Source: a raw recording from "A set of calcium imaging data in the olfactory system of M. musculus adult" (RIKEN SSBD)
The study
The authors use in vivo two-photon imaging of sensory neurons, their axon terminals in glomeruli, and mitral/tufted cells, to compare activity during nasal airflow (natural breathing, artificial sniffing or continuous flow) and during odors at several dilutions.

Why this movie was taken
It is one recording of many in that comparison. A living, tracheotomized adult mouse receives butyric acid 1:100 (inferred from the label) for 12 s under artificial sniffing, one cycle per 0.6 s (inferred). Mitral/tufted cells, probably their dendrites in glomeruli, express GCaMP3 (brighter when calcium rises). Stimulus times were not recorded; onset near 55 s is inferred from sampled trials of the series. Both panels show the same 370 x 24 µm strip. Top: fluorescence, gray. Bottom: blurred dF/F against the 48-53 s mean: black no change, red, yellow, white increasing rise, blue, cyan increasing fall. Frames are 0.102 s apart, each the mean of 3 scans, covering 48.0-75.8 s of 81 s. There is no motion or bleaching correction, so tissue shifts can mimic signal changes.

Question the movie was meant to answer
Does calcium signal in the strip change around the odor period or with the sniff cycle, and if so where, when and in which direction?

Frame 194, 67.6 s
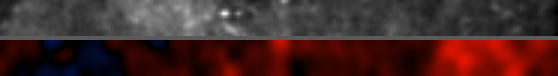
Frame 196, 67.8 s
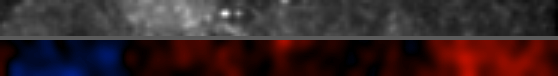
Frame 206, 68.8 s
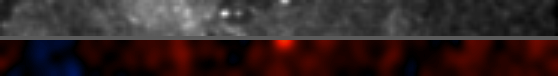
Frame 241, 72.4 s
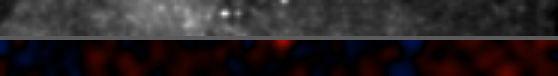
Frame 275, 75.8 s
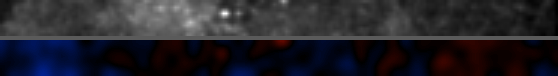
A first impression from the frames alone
An odor-excited region drops below its pre-odor level within one sniff of odor offset, up to a fixed border. Frames: from 67.6 s patchy falls merge into a zone roughly 75 µm wide that ends at the edge of the brightest zone. It reaches about -10% and later appears narrower (about 55 µm at 69.4 and 71.0 s) with a still sharp edge. It covers much more than the small focus that responded most steadily. The notes say the early fall repeats between trials. Inference: post-odor inhibition, loss of tonic airflow-driven input, or a slow blood-volume or focus change that the odor rise had masked. Decay of residual calcium and indicator should only approach baseline.

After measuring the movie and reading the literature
Glomerular zone dips below baseline after odor ends
In four of four trials from one mouse and one field, a zone about 45 µm wide (up to about 75 µm at first in three) that brightened during a smell became dimmer than before it within about half a second of the smell's apparent end, while its rhythm with each artificial sniff briefly weakened.

Dendrites of mitral and tufted cells in this strip follow each artificial sniff before any odor. The question was whether a zone that butyric acid excited then drops below its own starting level. No blank-air trial or static marker exists, so the cause cannot be settled here.

The drop is real in the pixels. The zone 10-52 µm from the left end averages +30% during odor and -5.9% in the first second after it, against -0.4% at 53-55 s. It lies below its pre-odor range in 4 of 4 trials (-5.8, -5.7, -2.6, -5.1%). In file 14, where the response ends about half a second later, the drop is later too. The early fall reaches 76-80 µm in 3 of 4 trials, then only about 54 µm. Two neighbouring compartments recover at different speeds; no edge moves.

The strip slides about 1 µm, but mostly before offset, and 1 µm changes this zone by at most 0.9%. Averaging three scans, the blur and the dF/F division did not create the effect, since the gray panel shows it too. A focus change is harder to exclude: a new spot enters the edge, the bright zone rises, and texture correlation falls.

The sniff rhythm adds evidence. Over 3 s after offset its amplitude in the falling zone is 0.45-0.68 of the pre-odor median, below every pre-odor window in 4 of 4. The mid zone also loses rhythm (0.56-0.65), while the weakly excited bright zone keeps it. An intact rhythm added to the same decay would have been recovered. Dimming of 5-10% cannot remove that much.

Against a single cause: the mid zone loses rhythm without an early fall, and the gap falls in 3 of 4 with rhythm near normal (0.81-0.92). In the falling zone the rhythm is not fully back later in three trials (0.91, 0.77, 0.85), and file 14 returns to its pre-odor range in windows from 0.8-1.1 s on. The rhythm loss is therefore seen, but not shown to produce the fall. The late -2 to -3% plateau, in 3 of 4, may be slow focus drift.

The source paper could not be read. The nearest paper opened, PMC13066794, reports that glomeruli responding to an odor are suppressed after offset in awake mice. Prolonged odor lowers later responses through the periphery, and airflow supports basal glomerular calcium. What remains as possibly new is the short loss of the odorless sniff response.

Verdict: observation confirmed in 4 of 4 trials of one field; neural post-odor suppression about 60%; a new case of a known kind.

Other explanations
1. Sideways shift: rejected as the cause of the L fall. The strip had already moved about 0.7-0.9 µm before offset and moves only about 0.2-0.3 µm more; 1 µm changes L by at most -0.9%. The whole-image test predicts -0.3 to -0.4% against -9 to -10% in gray units in three trials (-3.2% in file 11). It does account for part of the apparent falls near 158 and 280 µm.
2. Focus shift or tilt: about 18%, and the likeliest source of the late plateau. For: a new spot at the strip edge appears after offset and fades over seconds; bright rises as L falls; texture correlation in L is 0.96, 0.89, 0.91, 0.94 pre/post against 0.97-0.99 pre/pre; slope of post on pre pixels 0.74-0.84. Against: onset at offset in 4 of 4, and rhythm loss far above the 5-10% dimming. A plane change could also change the rhythm if it brings in other dendrites, so this is not excluded.
3. Blood volume or absorption: about 10%. Against: speed, and the size of the rhythm loss. No red channel.
4. Bleaching or baseline error: about 2%. Flat before odor, regional, starts at offset.
5. Sniff pump weaker at offset: about 5%. Against: bright keeps its rhythm at about 1.67 Hz in 4 of 4.
The remaining 5% is unassigned.

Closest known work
Nearest: PMC13066794 (opened). Two-photon GCaMP6f imaging of mitral/tufted dendrites by glomerulus in awake, head-fixed mice; ON and OFF patterns are anticorrelated and ON-responding glomeruli are suppressed after offset. Same compartment, method and sign. Left as new here: imposed sniffing in a tracheotomized mouse, and the size of the odorless sniff response just after offset, which I did not find in the passages read.
PMC4585128 (opened): 30 s of odor lowers later glomerular odor responses to about 70% for minutes, attributed to sensory neuron adaptation. Differs: odor test pulses, minutes.
PMC8059884 (opened): M/T suppression often accompanies glutamate below baseline. Differs: mainly during odor.
PMC13116878 (opened): nostril plugging lowers basal glomerular calcium. Differs: no odor offset.
PMC3610170 (opened): offset responses can follow sniff changes. Differs: sniffing is imposed here.
Patterson et al. 2013: seen only as a citation, not opened.

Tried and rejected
Sideways shift as cause. Bleaching or sloping baseline. Pump stopping. Rendering or blur of the dF/F panel: the gray panel gives the same fall and rhythm ratios. Residual decay hiding an intact rhythm: rejected by injection. The claim in my first draft that the rhythm mostly recovers: only partly true (late 0.77 in file 15). The fall as a simple map of sniff signal: correlation -0.54 to -0.64, but mid and gap contradict a simple link. The rightmost odor zone also loses rhythm early (0.48-0.80) but then exceeds its pre-odor value (1.09-1.86), and its residual odor decay is large, so it is not counted as support. The double spot as a focus marker: saturated and contaminated. First script failed on a missing module.

